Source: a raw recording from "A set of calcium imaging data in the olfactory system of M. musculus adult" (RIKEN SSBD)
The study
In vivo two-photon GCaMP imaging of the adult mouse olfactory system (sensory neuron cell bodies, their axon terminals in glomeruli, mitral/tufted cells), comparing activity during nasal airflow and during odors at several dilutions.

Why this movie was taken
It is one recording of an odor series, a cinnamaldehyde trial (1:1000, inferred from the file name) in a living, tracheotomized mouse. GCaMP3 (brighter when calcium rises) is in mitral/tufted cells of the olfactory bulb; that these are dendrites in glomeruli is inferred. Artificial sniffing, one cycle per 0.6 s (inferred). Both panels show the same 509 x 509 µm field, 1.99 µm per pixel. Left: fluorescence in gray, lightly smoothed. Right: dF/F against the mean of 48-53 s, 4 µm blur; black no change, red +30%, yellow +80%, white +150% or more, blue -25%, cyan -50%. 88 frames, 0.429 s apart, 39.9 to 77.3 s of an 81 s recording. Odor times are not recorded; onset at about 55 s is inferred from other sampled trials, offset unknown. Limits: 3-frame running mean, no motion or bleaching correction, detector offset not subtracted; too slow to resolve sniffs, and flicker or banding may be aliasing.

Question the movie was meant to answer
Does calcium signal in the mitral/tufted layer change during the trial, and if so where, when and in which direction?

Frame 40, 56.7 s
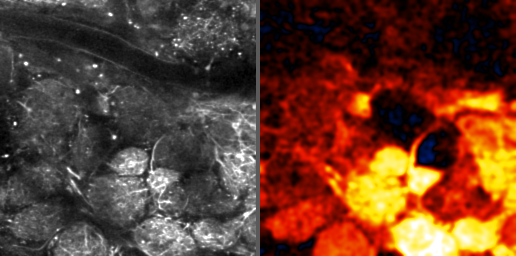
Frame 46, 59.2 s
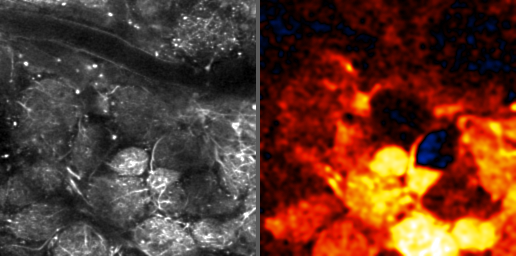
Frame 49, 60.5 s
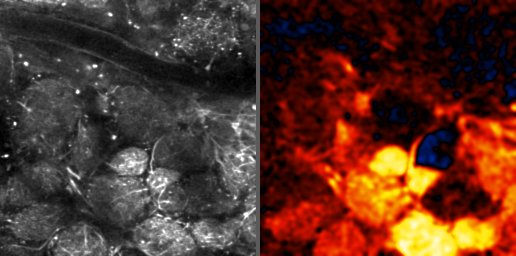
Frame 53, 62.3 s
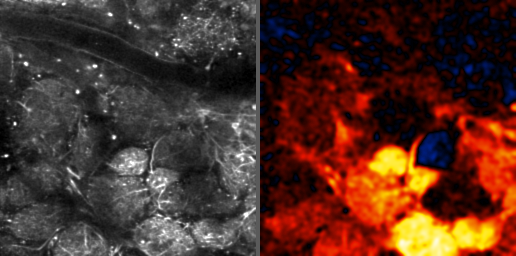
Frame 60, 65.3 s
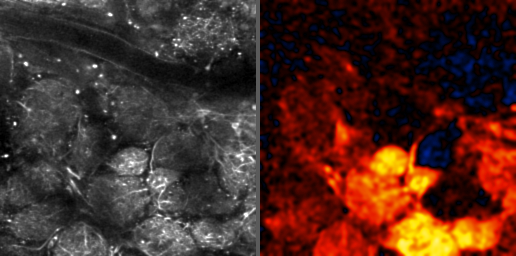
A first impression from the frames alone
One glomerulus is suppressed throughout the odor while its neighbours roughly double their calcium signal. Seen: the signal falls below reference at 56.7 s, first on the left beside the excited process and tufts. It covers most of the territory by 62.3 s, stays low to about 69 s, and has a sharp border. Established: interglomerular inhibition and loss of sensory drive can both suppress mitral/tufted dendrites. Inference: the left-first spread suits inhibition from the excited side, but more out-of-focus light on the right could delay the visible drop there. Scattered light from bright neighbours would hide suppression, so the true drop is probably larger.

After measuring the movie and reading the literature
An odor quiets one breath-driven smell-processing unit
In one mouse smelling cinnamaldehyde, one of 17 sampled patches of output-neuron branches, a patch that probably pulses with each artificial sniff, lost about 10-13% of its calcium signal while most others brightened, in both of two trials; the cause was not tested.

Not tested, because the files do not allow it: a blank, other dilutions, sensory-terminal imaging, receptor block and a sniff trace. The cause of what follows is open.

Cinnamaldehyde excites many glomeruli in this field, but one beside the oval glomerulus does the opposite. Of 17 regions sampled by hand, only this one is below baseline during the odor, by 10.2% and 12.5% in the two trials (c33). Pre-odor averages of similar length vary by about 1% (c21). Its outline repeats (overlap 0.80, c21). Movement is a fraction of a pixel, saturation is negligible, and the drop does not depend on brightness elsewhere in the same scan rows (c5, c21). The 3-frame running mean cannot create a plateau lasting many seconds, but it does blur onsets and makes the first and last frames unreliable (c17, c21). The observation is confirmed.

The interpretation needs trimming. The first reader favoured inhibition spreading from the excited left side, with out-of-focus light as the alternative. Raw signal does fall left-first in both trials (c17). Yet just after the neighbours fall, before this glomerulus recovers, raw strips from left to right are about equally low: -10 to -13% in the main movie and -13 to -18% in trial 6 (c33). Fits with four leak waveforms also give similar steps across the glomerulus, with leak rising to the right (c33). Out-of-focus light is the better account. Onset times from these fits scatter by over 2 s in trial 6, and in the main movie allow a delay of up to about 0.9 s on the right, so a small real delay is not excluded.

Before the odor the glomerulus pulses at 0.66 Hz, the alias expected of 0.6 s sniffs; it ranks second and first of 17. During the odor this falls about 40%, outside the pre-odor range (c33). Interference from leaked neighbour pulsing may contribute. The simplest inference is that the odor suppresses ongoing sniff-driven activity. The pulsing is not sufficient: two lower-left regions pulse about as strongly and rise. Timing is also imperfect: neighbours respond about 0.6 s earlier in trial 6, whereas the suppressed glomerulus shifts by 1.5-1.9 s (c21). Recovery trails the neighbours by 1.4-2.8 s (c21).

Circuit inhibition and reduced sensory input remain rivals. Suppressed mitral/tufted glomeruli among excited ones are already described (PMC11908152, c15), suppression is known to depend on ongoing activity (PMC6597857, c20), and airflow-driven baselines differ among glomeruli (PMC13116878, c14). The probable source paper could not be opened, and the file name suggests that it plots this series. What remains is a clean example, in one field of one mouse, of a known kind of response.

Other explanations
1. Inhibition spreading from the excited left side (first reader). For: raw left-first order in 2 of 2 trials (c17). Against: even drop after neighbours fall, 2 of 2 trials; near-even fitted steps (c33). Fitted onsets with free start are the same or up to 0.9 s later on the right in the main movie, so a delay under about 1 s is not excluded; in trial 6 they scatter 54.7-57.3 s with no order (c33). About 0.15.
2. Reduced sensory drive (receptor inhibition by the odor, or presynaptic inhibition). For: strongly pulsing before odor, less during (c33). Against: terminals not imaged; equally pulsing glomeruli rise. About 0.4.
3. Intra- or interglomerular circuit inhibition. For: very strong activation on several sides; inhibition known in this layer (c15). Against: no direct test; recovery lags the neighbours by 1.4-2.8 s (c21), which neither mechanism predicts specifically. About 0.55.
4. Motion, focus, detector undershoot, bleaching. Against: small shifts, row-independent, reversible, repeated (c5, c21). Under 0.05.
5. Hemodynamic absorption. Not tested directly; sharp glomerular border and no drop in nearby regions argue against. Under 0.05.

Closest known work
Nearest: PMC11908152 (opened in passages, c15, c18): two-photon GCaMP6f of mitral/tufted glomeruli in awake mice; odors give mixed excited and suppressed glomeruli in one field; model includes spontaneously active inputs suppressed by interglomerular inhibition. Same: suppressed glomeruli among excited ones. Differs: awake mice, another indicator, no link to sniff pulsing in the passages read. What is left as new here: only this cinnamaldehyde example, with strong pre-odor pulsing in the suppressed glomerulus and an even drop once leak has gone.
PMC6597857 (opened in passages, c20): artificial inhalation; suppression visible only when ongoing activity is high. Differs: single cells, slower inhalation.
PMC13116878 (opened in passages, c14, c29): glomerulus-specific basal activity partly driven by airflow; cites Iwata 2017 for airflow responses. Differs: basal maps.
PMC7335155 (opened in passages, c25, c26): mentions inhibitory responses in sensory-neuron glomeruli. Differs: sensory neurons, odor mixtures.
PMC6367436 (opened in passages, c27): lateral inhibition from about 5% of surrounding glomeruli, unorganised. Differs: optogenetics, spikes.
Economo et al. 2016 (id PMC6474342 read from a run-together citation, c27) and PMC7443284 could not be opened (c30, c31).

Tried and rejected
1. Airflow switched on at 40 s: the glomerulus reads -14 to -15% in the first frame of both movies (c9). That frame is a 2-frame mean (noise about 1.2 times the rest, correlation about 0.8 with frame 2, c17). Extrapolating the aliased sniff predicts -9.0 and -10.5% there, and +11.8 and +12.0% in the last frame against +12.3 and +9.6% seen (c21). Mostly an averaging edge effect; 4-5% of the first-frame dip is left unexplained.
2. Baseline pulsing predicts suppression: rejected, several pulsing regions rise (c33).
3. First-frame map against odor map: correlation 0.01-0.02 (c13).
4. Onset delay between excitation and suppression: half-times of the left part are +0.65 s in one trial and -0.3 s in the other relative to neighbours (c21); not resolvable under the 3-frame mean and the alias.
5. Fixed-onset leak fit (c21) was redone with free onset and four leak waveforms (c33): steps stay near-even, onsets do not become reliable.

